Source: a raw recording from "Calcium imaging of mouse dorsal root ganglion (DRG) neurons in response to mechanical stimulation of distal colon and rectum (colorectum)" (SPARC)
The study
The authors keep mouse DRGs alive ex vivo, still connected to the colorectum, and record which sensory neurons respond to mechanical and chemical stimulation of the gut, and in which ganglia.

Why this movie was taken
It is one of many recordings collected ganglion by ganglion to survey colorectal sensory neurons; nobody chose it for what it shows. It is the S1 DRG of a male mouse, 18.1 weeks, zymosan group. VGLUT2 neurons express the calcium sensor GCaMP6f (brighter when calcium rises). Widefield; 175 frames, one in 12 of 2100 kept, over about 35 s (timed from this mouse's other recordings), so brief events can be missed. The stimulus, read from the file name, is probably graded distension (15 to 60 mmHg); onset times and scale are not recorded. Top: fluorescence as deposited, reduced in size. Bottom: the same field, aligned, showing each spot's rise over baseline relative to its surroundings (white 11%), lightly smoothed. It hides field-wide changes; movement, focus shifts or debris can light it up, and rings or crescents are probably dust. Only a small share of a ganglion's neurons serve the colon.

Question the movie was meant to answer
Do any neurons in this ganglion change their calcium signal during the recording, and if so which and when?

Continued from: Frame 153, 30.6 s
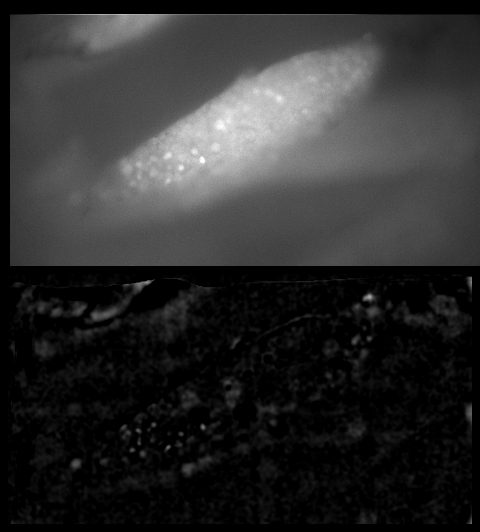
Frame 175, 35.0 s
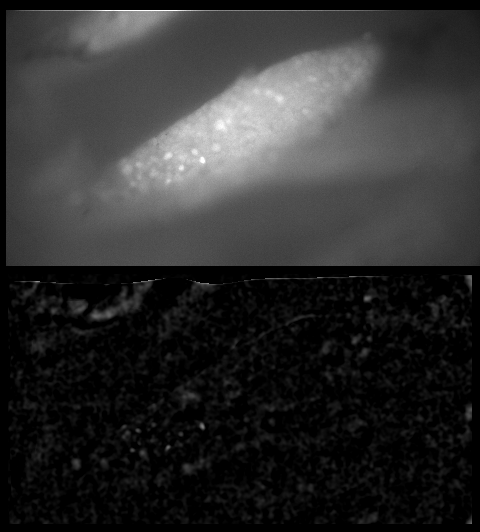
The ganglion settles after its fourth pull, and to the end of the recording no sensory neuron shows a calcium rise separable from movement. It returns mostly by about 31.4 s, then very slowly, and stays about one and a half soma diameters short of its starting place, as expected of stretched tissue relaxing. Each earlier pull followed the previous release within about 1.7 s, but none follows here in over four seconds. A sequence that stops after four steps matches the four pressures used in earlier work of this kind [PMC6513768], so the stimulus has probably ended.

At about 31.4 s part of the end cluster dims together and recovers within about half a second. Such a brief shared dip fits momentary blur better than calcium leaving many neurons at once. The outlying and far-tip spots fade mainly while the ganglion is still returning and then hold as it rests, so their signal follows position. The brightest soma stays slightly raised, at the level it had after the third recoil, when the ganglion lay in nearly the same place.

Across the sampled frames, then, I cannot identify a responding neuron. Colorectal afferents here may have been absent, below threshold, out of focus, or masked by movement.

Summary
In this S1 ganglion, sensory somata should report spikes arriving from gut endings: spikes open voltage-gated calcium channels and GCaMP6f brightens. Stretch-sensitive colorectal afferents do this when the gut distends [PMC6513768]. Here the ganglion's visible behaviour was mechanical. After six still seconds it was displaced four times in the same direction, from about 6.4, 12.5, 18.9 and 25.4 s, and released near 10.8, 17.2, 23.8 and 30.3 s. The excursions grew from less than one soma diameter to about two and a half, five and six. The last two began with a jump and then crept; the last three ended in an abrupt recoil, with a return that grew less complete. Four growing pulls of nearly 5 s, with about 1.6 s between them, match the four 5 s pressure steps (15, 30, 45, 60 mmHg) published for this kind of preparation [PMC6513768]. The ganglion therefore probably registers each distension through its nerve. The same ganglion stays still in its recording with shear flow, and an L2 ganglion from this dataset also shifts four times during distension. The stimulus record itself is missing, so this remains an inference. As the pulls deepened, both ends of the ganglion came into focus and its middle blurred, which explains most of the local brightening and dimming.

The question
I cannot identify any neuron with a calcium response separable from movement. Through the first, gentle excursion and the early part of the second the tissue stayed nearly in place and in focus, and no soma changed by more than about 2%. During the larger pulls the brightness of individual somata follows the position of the ganglion; an independent change of about 5% or more would have stood out in the cells in view, but smaller or brief ones would not. For comparison, a responding neuron in another S1 ganglion of this dataset rises by about 40%, stays raised and decays over a second or more. The best candidate here, the outlying spot, follows displacement almost exactly, so it is not good evidence of calcium. Few responders are expected: in earlier work only 8.3% of the colorectal afferents recorded lay in S1 [PMC6513768]. Events between sampled frames, deep cells and blurred mid-ganglion cells remain unchecked.

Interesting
1. The ganglion's movement may serve as an unplanned record of the stimulus. Its timing and growing size fit pressure steps, and the jump, creep, recoil and leftover offset fit a viscoelastic nerve and gut. The movement is certain, its source probable. Gut contraction is less likely if the bath contained nifedipine, as in earlier work [PMC6513768]. Recording gut pressure and fixed reference beads together with the ganglion would test it; clamping the nerve between gut and ganglion should stop the pulls.

2. The outlying spot may be a neuron displaced along a root or nerve. It is present as a faint, blurred disc from the start and sharpens with each pull, so its brightening needs no calcium change. I have low confidence in its identity. Depth imaging, a calcium-insensitive red marker in the same cells, and pelvic-nerve stimulation would show whether it is a neuron, whether its calcium changes, and whether it has a pelvic-nerve axon.

3. About a dozen somata are brighter than their neighbours from the start, most of them recognisable to the end. They could hold more sensor, have higher resting calcium, or lie shallower. The difference in brightness is clear, its cause unknown. Calcium-lifetime or ratiometric imaging, followed by staining for subtype markers and comparison with untreated mice, would separate these and test any link to zymosan.

